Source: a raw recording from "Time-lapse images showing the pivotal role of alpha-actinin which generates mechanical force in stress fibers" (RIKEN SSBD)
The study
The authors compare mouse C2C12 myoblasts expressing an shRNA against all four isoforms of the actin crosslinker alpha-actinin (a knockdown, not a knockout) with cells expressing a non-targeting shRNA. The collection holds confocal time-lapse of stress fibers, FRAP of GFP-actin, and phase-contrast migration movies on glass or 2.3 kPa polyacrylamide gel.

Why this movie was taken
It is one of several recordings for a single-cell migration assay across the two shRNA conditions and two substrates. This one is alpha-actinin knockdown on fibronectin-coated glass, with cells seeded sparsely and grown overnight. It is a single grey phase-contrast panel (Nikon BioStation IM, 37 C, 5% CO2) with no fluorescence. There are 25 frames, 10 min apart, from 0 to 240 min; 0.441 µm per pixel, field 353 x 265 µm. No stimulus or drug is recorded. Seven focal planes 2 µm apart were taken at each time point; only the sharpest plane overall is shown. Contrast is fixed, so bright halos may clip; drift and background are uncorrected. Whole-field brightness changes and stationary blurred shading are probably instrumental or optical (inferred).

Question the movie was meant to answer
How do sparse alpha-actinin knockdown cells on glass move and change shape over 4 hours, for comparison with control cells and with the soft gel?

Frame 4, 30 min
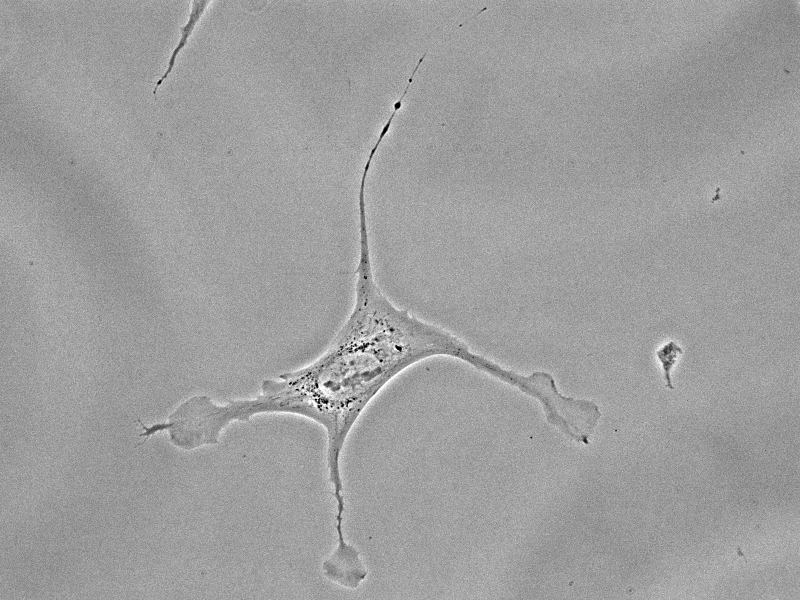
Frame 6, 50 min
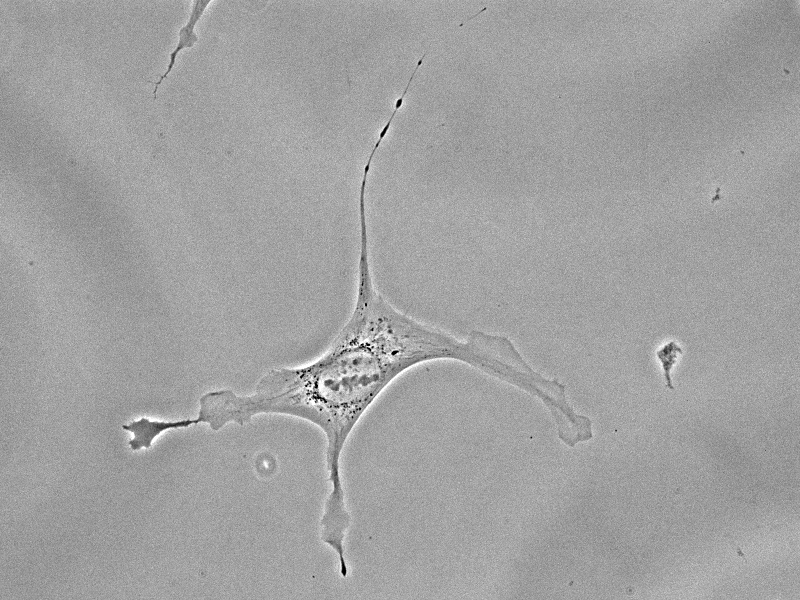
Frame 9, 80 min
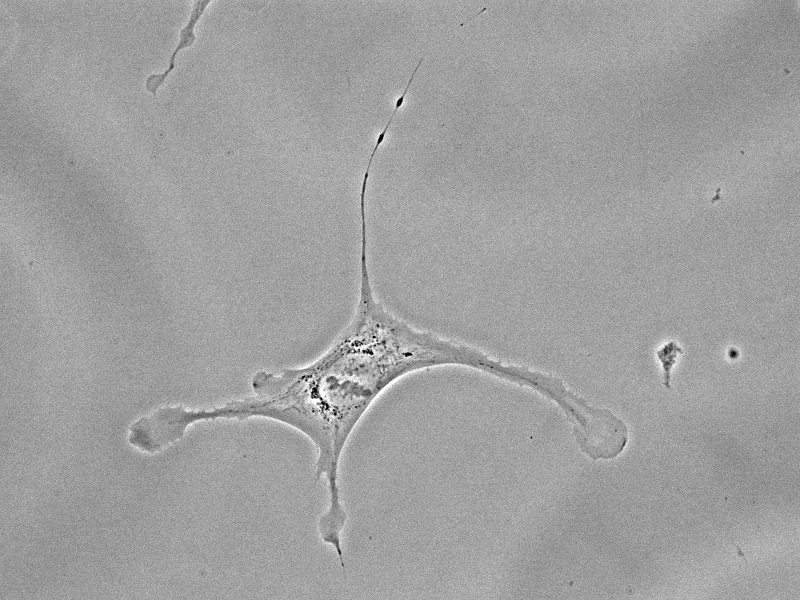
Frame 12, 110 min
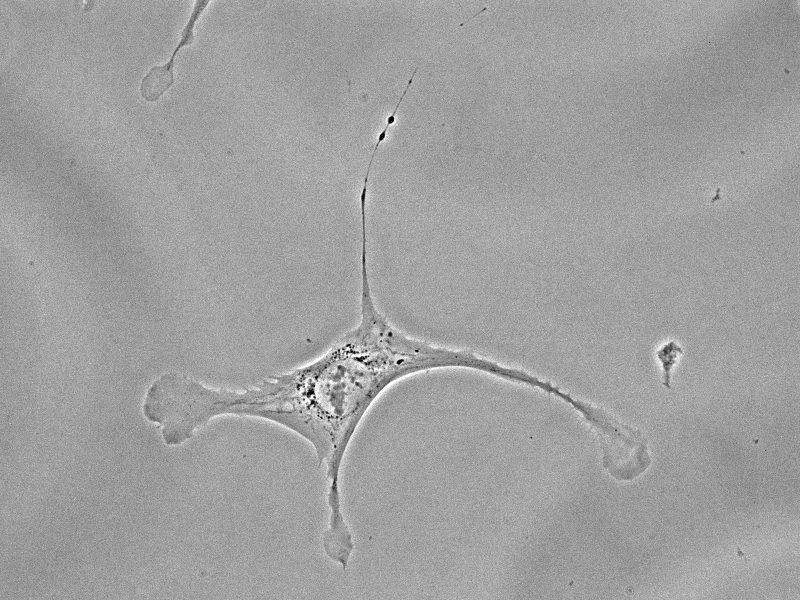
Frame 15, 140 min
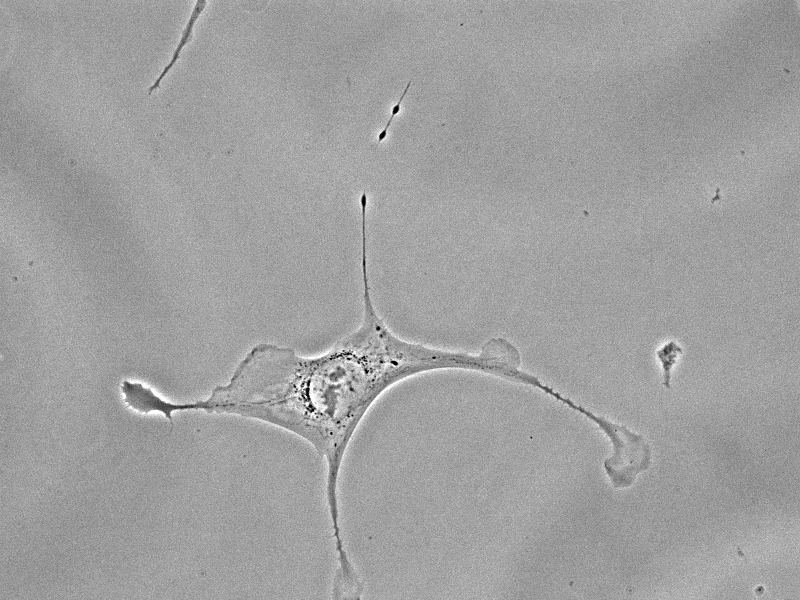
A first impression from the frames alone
One edge site next to the nucleus launches a new sheet about every 40-60 min. Seen: small ruffling buds appear on the same stretch of edge at about 30-40, 80, 130, 170 and 230 min, although the edge and nucleus shift by several to about 14 µm. The 80 and 130 min buds become sheets that spread along the opposite arm. The notes describe each bud separately, but not as a recurring site. Inference: this may be a local oscillator, such as an excitable actin/Rac focus, a persistent adhesion cluster, or organelle delivery from the crowded perinuclear zone. Known growth-cone-like waves are usually described as starting near the neurite base, but a timed site in a myoblast is not explained by the background. There are only five events at 10 min sampling, and the link from the first bud to its sheet is the weakest.

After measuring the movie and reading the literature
A recurring launch spot for travelling cell-edge sheets
In one mouse muscle-precursor cell, thin sheets of membrane budded five times in four hours near the same corner where an arm joins the cell body; two clearly travelled along the arm, one grew into a new arm, other edges launched sheets too, and five events cannot show a clock.

What was not tested comes first. No curvature test of launch sites, no measured link between a sheet's arrival and the next launch, and no test of left-right coincidence was run; actin, Rac, adhesion and tension were not imaged. The test for the same clustering in other movies came out against it, 0 of 3.

What is seen: on the upper-left edge of this one cell, where a smooth concave arc meets the left arm, five buds appear at 30-40, 80, 130, 170 and about 230 min. The field does not drift, and the buds lie within 17 um of one another. Two (80, 130) become sheets that creep to the arm tip at 1.3-1.4 um/min; a third (230) has set out when the movie ends. The 170 min bud grows into a new upward arm. The first leaves a low shoulder, and its link to a sheet seen further out at 50 min is unproven.

The site is favoured, not exclusive. Sheets at 10-30 min start without it, the right arm launches its own, and the densest onset cluster is on the lower arm. Here 4-5 onsets were counted where 1.1-1.4 are expected, P 0.01-0.03, uncorrected for choosing the site afterwards; one counted onset is not a visible bud, and the 170 min bud is missed. The even spacing (50, 50, 40, 60 min) arises in 11-36% of draws if a site cannot fire again for 30-40 min.

Other cells, by eye only: 2 of 5 movies. One knockdown cell buds three times from one edge, and one control cell launches sheets repeatedly at one arm base. Nothing here ties the behaviour to alpha-actinin.

My reading, at about even odds, is that edge shape favours restarting sheets at this corner after a dead time. Against it: the upper-left arc is not always quiet, the 170 min bud starts before the previous sheet has stopped, and tip darkening does not follow every launch. A whole-cell source, chance grouping and a local oscillator remain open.

Raw data: only the sharpest of 7 planes is shown, so a lifting sheet could be missed or darkened. Sampling at 10 min rounds every interval and hides short ruffles, and could make the timing look more even; it cannot place large buds repeatedly at one corner.

The nearest paper opened is PMC5372798: neuronal waves launched at neurite bases at mean intervals of 27-91 min. C2C12 cells on fibres also carry wave-like ruffles (PMC7374753). What is left is a re-used corner in one myoblast on flat glass. The probable source paper could not be read.

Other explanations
(1) Local timed oscillator at a persistent focus, about 10%. For: low CV, nearly fixed place. Against: five events at 10 min sampling; a 30-40 min dead time gives the same regularity; other sites fire.
(2) Whole-cell or soma wave source that feeds several exits, about 20%. For: right-arm launches coincide with 3 of 5 at this site (40-50, 130-140, 220-230). Against: 2 of 5 (80, 170) have no right-arm partner; coincidence was not tested.
(3) Chance grouping of random ruffles chosen after looking, about 18%. For: uncorrected P only 0.01-0.03, stronger clustering elsewhere, 0 of 3 other movies significant. Against: large buds repeat at one corner while the lower-right arc shows none.
(4) Artefact of drift, focus or segmentation, about 2%: debris is fixed and buds are visible directly.
(5) Alpha-actinin loss as the cause: untested; by eye one control cell also does it, in a differently shaped cell, so no comparison of rates is possible.

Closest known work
Nearest opened: PMC5372798 (passages). Neuronal actin waves start at the soma and run to the tip; intervals along one neurite 27 +/- 17 min on 2 um stripes and 91 +/- 66 min on 6 um stripes, scaling with the width of the proximal segment; the tip retracts as a wave leaves; build-up to a threshold proposed. Same: repeated launches from an arm base at tens of minutes. Differs: neurons. It also mentions fin-like waves in 3T3 cells on nanofibres. Left as new: one corner of a myoblast on flat glass re-used five times, and one launch turning into a new arm.
PMC5741660 (passages): waves from the neurite base, 2-3 per hour, 2-3 um/min; here slower and about one per 50 min.
PMC13538037 (passages): soma-initiated Arp2/3 oscillator in neurons, 2.6 waves per hour.
PMC7374753 (passages): C2C12 among cells on fibres with ruffles likened to cyclic actin waves, 6.58 um/min; no recurring corner in the passages read.
PMC4805541: abstract only; waves stochastic. Guetta-Terrier 2015 JCB: seen only as a citation.

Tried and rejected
Drift or brightness artefact: rejected. Clock: not separable from a process with a 30-40 min dead time. Exclusive launch site: rejected. All buds feeding the opposite arm: rejected for 170, unproven for 30-40. Strict relay (next launch only after arrival): rejected by the 170 min bud. Significant repeat in other movies: not found, 0 of 3; the detector misses the 170 min bud and picks up halo changes, so this is weak negative evidence. Not run: curvature test, left-right coincidence test, tip-intensity measurement.

